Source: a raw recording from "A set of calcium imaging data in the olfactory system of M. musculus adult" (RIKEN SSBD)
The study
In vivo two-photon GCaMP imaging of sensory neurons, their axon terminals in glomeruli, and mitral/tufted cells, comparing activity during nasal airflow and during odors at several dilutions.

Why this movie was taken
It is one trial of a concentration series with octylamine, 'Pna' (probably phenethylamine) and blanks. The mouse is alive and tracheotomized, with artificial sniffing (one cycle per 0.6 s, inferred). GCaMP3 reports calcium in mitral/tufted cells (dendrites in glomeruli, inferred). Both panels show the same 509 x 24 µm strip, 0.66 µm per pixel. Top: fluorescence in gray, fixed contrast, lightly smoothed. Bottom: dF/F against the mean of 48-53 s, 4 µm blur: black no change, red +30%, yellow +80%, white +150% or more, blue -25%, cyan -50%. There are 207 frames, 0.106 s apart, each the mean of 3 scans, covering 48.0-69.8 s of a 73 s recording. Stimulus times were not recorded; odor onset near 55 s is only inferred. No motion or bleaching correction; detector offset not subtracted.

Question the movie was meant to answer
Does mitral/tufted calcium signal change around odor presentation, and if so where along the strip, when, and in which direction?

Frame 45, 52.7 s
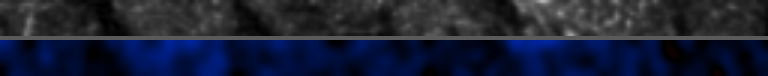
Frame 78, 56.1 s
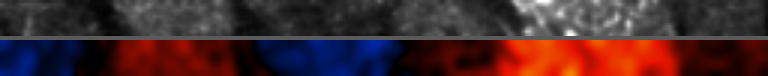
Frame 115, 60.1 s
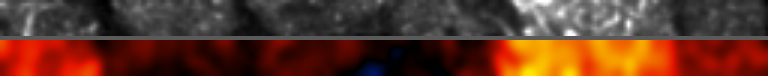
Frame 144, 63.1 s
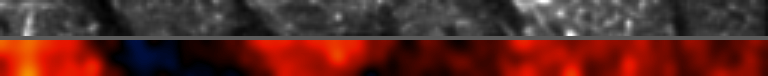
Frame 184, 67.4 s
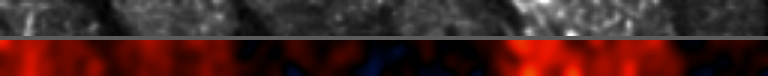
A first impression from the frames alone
Near-baseline signal in the fourth tuft may hide suppression of a response present in the blank. Seen: after a brief first-sniff rise (+20-24% in the notes), the fourth tuft is weak or below its mean in many displayed frames from 57.9 to 61.0 s, most clearly toward the brightest glomerulus. The summary reports that a blank trial of this field raises the fourth tuft by about 20-28% on average over roughly the same period. Inference: relative to blank air, octylamine may cancel most of this response, so dF/F near zero would be a balance of carrier-driven excitation and odor-driven inhibition. The notes treat this tuft only as weakly responding.

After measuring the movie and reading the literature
A quiet glomerulus keeps pulsing, but later
In one mouse, one smell-processing unit that looks almost unresponsive to strong octylamine on average still pulses with every artificial sniff but about 55-80 ms later in both octylamine trials examined, so its flat average is misleading; whether the odor cancels a response seen in the single no-odor trial is untested.

The tests that would prove the reader's idea cannot be run: there is one blank, no sensory-axon recording of this glomerulus and no block of inhibition. What follows is one mouse, one glomerular tuft and one trial per condition.

Mitral and tufted cells report sensory drive and bulbar inhibition together, so a flat average need not mean no response. The core numbers hold. After an early rise of about 12%, the tuft averages +2.2% late in octylamine 1:300 and +19.1% in the blank. Octylamine 1:900 is intermediate. Two parts fail. Individual dark or blue frames are mostly sniff troughs, since half of baseline frames are also below zero. And the deficit is largest on the side away from the brightest glomerulus, although spilled light may lift the near side.

Some evidence does not need the blank. The tuft keeps pulsing with each sniff, but the pulse lags by 33 degrees at 1:300 and 45-48 at 1:900 (2 of 2 trials; about 55-80 ms). The blank shows 1-2 degrees and the Pna trials 7-10. Phase is stable within 4 degrees at baseline in all five movies and returns after odor. Subtracting possible spill enlarges the lag. A neighbouring tuft, T3, also lags by 21 degrees in both octylamine trials, so the effect is not peculiar to this tuft.

Other results go against a simple balance. The jump at odor offset is large at 1:300 (+16 points) but nearly absent at 1:900 (+2), so it is clear in 1 of 2 trials. The lag is not larger at the higher dose. The weaker Pna dilution exceeds the blank, though in another focal plane. The blank also excites the neighbouring bright glomerulus late and is displayed about twice as bright, so it may reflect a valve, pressure or trace odor.

I infer that sniff-locked drive meets an odor-dependent opposing process. Bulbar inhibition fits: responses that fall at higher concentration are common in mitral/tufted glomeruli, and offset rises are known. Receptor antagonism or adaptation fits nearly as well, and late added excitation could produce the lag alone. Averaging three scans and slow GCaMP3 blur the pulse but should not make a lag limited to certain tufts and odors; the mean dF/F is more vulnerable to reference and offset choices.

The probable source, Iwata and colleagues 2017, was not readable; its title concerns phase coding of odor identity, so the delay is probably its theme (inference). Cancellation of the blank response remains untested.

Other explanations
1. Sensory-neuron adaptation or receptor inhibition, with odor-altered input timing. For: early rise then decay; antagonism in sensory axons is widespread. Against: does not readily give the oca300 offset rise, though release from receptor inhibition could. About 35%; cannot be separated here.

2. The blank is an outlier or a different stimulus (valve, pressure, trace odor, first trial). For: single trial; display about twice as bright in most regions (T2 0.383 v 0.178; dark gap 0.116 v 0.060) but T5 only 1.5 times; T5 also responds. Against: cannot explain the within-trial lag. About 35% as the cause of the mean difference.

3. Trial-order adaptation (order inferred from file numbers). Against: pna2700, the last trial, has the largest T4 rise, +26%; but it is in a different focal plane (r 0.30-0.41). About 15%.

4. Light spill from T5. Against for the lag: subtracting 10-20% of T5 makes the lag larger (41-54 deg oca300, 55-68 deg oca900), and T4L lags equally. But the same subtraction drives the oca300 T4 mean to -2.2 to -6.7% and pulls all odor means down, so the mean itself depends on an unknown spill. Spill thus might hide net suppression rather than create it.

5. Pump drift, motion or focus. Baseline phase is stable and T5, T6 do not lag; within-trial shift 0.0 px. About 5%.

6. Late added excitation instead of inhibition. Explains the lag but not the low mean. About 15%.

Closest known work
Nearest opened: PMC11908152 (passages): two-photon mitral/tufted glomeruli over concentrations; glomeruli whose response rises then falls with concentration are common, explained by rising inhibition. Same: weaker T4 response at the higher octylamine dose. Differs: many trials, no blank subtraction or sniff phase in the passages read.

PMC7378796 (passages): sniff-locking by calcium imaging, with odor-evoked phase shift in putative mitral cells and inhalation-linked hyperpolarization in putative tufted cells; reports phase ADVANCE during excitation, here a delay.

PMC13066794 (passages): offset responses inverted relative to odor responses, attributed to release from inhibition. Same: oca300 offset rise. Differs: T4 is not net suppressed and oca900 barely rebounds.

PMC6597857 (passages): artificial inhalation; clean-air responses and inhalation-linked suppression.

PMC7335155 (passages): widespread antagonism in sensory axons; rival 1.

PMC6397952 (passages): ON/OFF-like concentration-change cells.

PMC13116878 (passages): airflow responses in about half of sensory glomeruli and 80% for mitral dendrites, as cited there.

Left as new: only the combination in one glomerulus, a near-zero mean with a delayed sniff pulse. The unread source paper may already contain it.

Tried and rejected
Gradient toward T5: reversed. Blue frames as suppression: rejected, since baseline is below zero half the time. Offset rise as a general octylamine effect: not supported, 1 of 2 trials. Delay as dose-dependent: not supported, larger at 1:900. Delay as special to T4: rejected, T3 also lags 21 deg in 2 of 2 octylamine trials. Saturation: under 0.1% of gray pixels. Motion: 0.0-0.2 px. T5 spill as cause of the lag: rejected. Pna as strict concentration controls: downgraded for focal plane. Fixed window for oca900: misleading (+15% against +10% aligned). Controls: baseline phase is stable within +/-4 deg in 5 of 5 movies, and the blank's T4 pulse grows from 8 to 12% with no shift. Processing: each frame averages 3 scans (0.106 s), about 5.7 samples per 0.6 s cycle, and GCaMP3 is slow; this blurs pulse shape and size but should not create a lag confined to certain tufts, odors and the odor period. The 48-53 s reference, undeducted offset and 4 um blur do affect mean dF/F and comparisons between trials. The excerpt omits the first 48 s, so earlier history is unseen.

